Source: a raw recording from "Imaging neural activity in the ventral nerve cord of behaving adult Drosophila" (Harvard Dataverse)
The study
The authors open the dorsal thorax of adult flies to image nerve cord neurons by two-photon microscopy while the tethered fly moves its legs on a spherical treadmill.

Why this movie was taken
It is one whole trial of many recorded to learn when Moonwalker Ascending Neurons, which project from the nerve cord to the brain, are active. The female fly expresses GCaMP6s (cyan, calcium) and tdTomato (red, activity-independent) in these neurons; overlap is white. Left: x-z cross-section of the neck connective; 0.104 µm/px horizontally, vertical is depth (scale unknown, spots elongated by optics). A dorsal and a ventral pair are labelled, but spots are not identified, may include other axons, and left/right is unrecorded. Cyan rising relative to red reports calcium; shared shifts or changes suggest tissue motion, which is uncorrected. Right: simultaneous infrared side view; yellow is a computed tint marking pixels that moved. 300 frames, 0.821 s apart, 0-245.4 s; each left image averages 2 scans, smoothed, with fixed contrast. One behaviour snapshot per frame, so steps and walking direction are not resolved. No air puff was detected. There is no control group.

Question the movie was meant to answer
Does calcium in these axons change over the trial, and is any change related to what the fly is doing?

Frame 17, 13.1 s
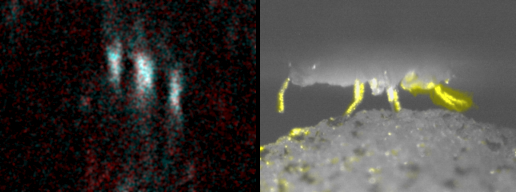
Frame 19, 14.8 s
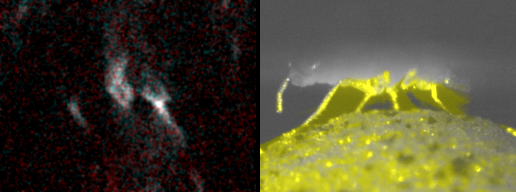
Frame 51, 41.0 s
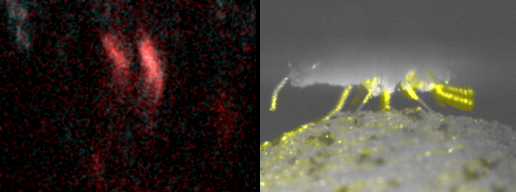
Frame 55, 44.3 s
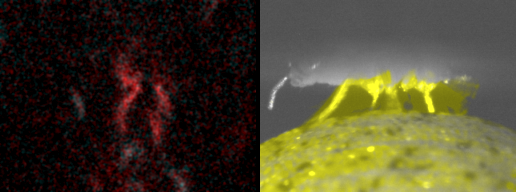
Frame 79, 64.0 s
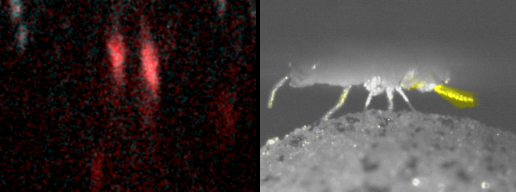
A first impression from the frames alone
Joint calcium bursts tend to coincide with movement of the abdominal-end appendage. GCaMP6s rises against tdTomato in both axons together. Earlier counts from this trial put 17 of the 21 sharpest rises in the fifth of samples with most appendage movement; two other trials of this fly lean the same way, with 12 and 8 of 21. Ordinary walking at 23-33 and 77-89 s moves the legs and ball just as much with low calcium. The axons may therefore report an abdominal or whole-body action, which would be a more specific ascending signal than stepping. The appendage is not identified: it could be the abdomen tip, part of a hind leg or another part. It also moves without a sharp rise, for example at 240.5 s, so the link is not one to one. Vigorous movement in general could drive both.

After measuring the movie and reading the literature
Ascending neurons fire when tail-end rod swings
In three recordings of one tethered fly, 44 of the 63 sharpest rises in calcium in a pair of nerve fibres running to the brain came in the moments when a thin rod at the tip of the abdomen moved most (about 12 expected by chance); whether the abdomen or an already described whole-body push is the cause was not tested.

Three tests are missing and come first: pushing could not be scored, no second fly shows the rod, and nothing tests cause. The result is an association in one animal.

Moonwalker ascending neurons run from the nerve cord to the brain. In this trial the two central axons brighten together in sharp bursts while the calcium-independent red marker stays flat. A thin rod hangs from the abdomen tip. In the main trial 19 of the 21 sharpest rises fall in the fifth of frames in which the rod moves most, in the same frame; in two further trials of this fly the counts are 13 and 12, together 44 of 63 against about 12 expected. Other cut-offs, a red-only axon mask and decay corrections from 1 to 4 s agree. The link survives removing 40 components of all other side-view movement, and the rod alone predicts held-out calcium change better than the body alone in 3 of 3 trials. Averaging two scans hides which comes first but cannot align calcium with a separate camera.

Several measurements limit the claim. 18, 15 and 15 of the 60 largest rod movements have no rise. In frames with a still ball the link is absent in two trials and weak in the third. Movement of the visible abdominal underside follows calcium change only weakly. Tissue shift is weakly related to both signals.

What the rod is, is open. Six legs seem visible besides it, so it is probably not a leg; it may be a wing tip, a terminal structure or debris. The abdomen was glued down, so its movement may mark straining.

The nearest known result is the source paper, PMC6197219: bursts in the dorsal pair occur when flies push down with all six legs, with brief back-and-forth ball rotation. PMC10076225 finds the same line tuned to pushing and backward walking more than forward walking. I think the rod most likely marks that push (about 60%). My own evidence for pushing is thin: a few frames show planted legs, but ball movement is above average at rises and foreleg movement is not reliably reduced, so two supports I first saw are withdrawn. A specific abdominal signal stays possible (about 25%).

The reader's observation is confirmed. A signal more specific than general stepping is supported in this fly; its abdominal identity is not shown. What is left as new is a same-frame link to an unidentified abdominal-tip structure. The deciding test is full-rate video with abdomen angle, leg extension and signed ball rotation as competing predictors, in several flies.

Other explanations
(1) Specific abdominal signal (axons report abdominal contraction or bending): about 25%. For: the rod outpredicts all other side-view movement in held-out data and survives 40 body components. Against: 18, 15 and 15 of 60 large rod swings have no rise; no relation in ball-still frames in two of three trials, where a pure abdominal signal should persist, though the rod moves little there; pushing was not regressed out.
(2) General vigour or arousal: about 9%. For: ball movement is above average at rises, beyond most shifts in 1620 and 1549 (0.993, 0.971). Against: top-fifth ball movement holds only 4, 6, 2 of 21 rises, and among walking frames the ratio rises on average mainly in the highest rod tercile.
(3) Tissue-motion artefact: about 4%. Against: green rises without red, red change versus rod rho 0.015, 0.002, -0.017, red-only mask gives the same counts. For: tissue shift is weakly related to both.
(4) Chance or post-hoc choice: about 2%.
Rod identity is open: by eye six legs seem visible besides it (main 281 and 111, 1549 150), so probably not a leg; a wing tip, extruded terminal structure or debris are all possible.
COULD PROCESSING MAKE IT? No projection is used: each image is a mean of 2 scans of one section. Averaging and a 0.82 s window hide which comes first and can blend moving axons, but cannot align green with a separate camera. Whole trials were used, so no excerpting. The sharpest-21 and top-fifth cut-offs are arbitrary; other cut-offs hold. Clipped pixels (at most 0.4-2% of the left panel) and unknown contrast offsets make ratios relative only.

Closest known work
PMC6197219 (opened): same dataset and driver line, same joint events; correlate is a six-leg push. Left as new: the same-frame link to an abdominal-tip structure, seen in one fly.
PMC10076225 (opened, passages): same MAN driver line in other flies; prominent encoding of pushing and backward walking, weaker forward walking; legs and abdomen were tracked. Differs: no passage I read relates MAN activity to abdomen movement; its Extended Data Fig. 7 was not viewed.
PMC11446846 (halting; seen in search results only) and PMC4425497 (ovipositor extension; search only): nearby topics, not opened.

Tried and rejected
First ROI on the right-end limbs: forelegs, chance counts in main, 1549 and fly4, 8/21 in 1620. Calcium level against total movement: weak (rho 0.18-0.25 in main). Rod versus ratio change in ball-still frames: absent in main and 1620, weak in 1549. Rod frames with versus without a rise: only hind/mid-leg movement in main differs (0.59 vs 0.65, p=0.024, uncorrected). A dip in ball movement at rises, which I first read from the main average of 12 onsets: not supported by a check, withdrawn. Reduced foreleg swings at rises: not reliable, withdrawn. Adding the body model to the rod lowers held-out prediction in main and 1620 and helps only in 1549. Abdomen underside movement: weak in all (rho 0.05, 0.16, 0.34 with ratio change), which does not help an abdominal reading. Fly4: no rod. Eight literature searches: no direct report of abdomen-linked activity in these neurons found.

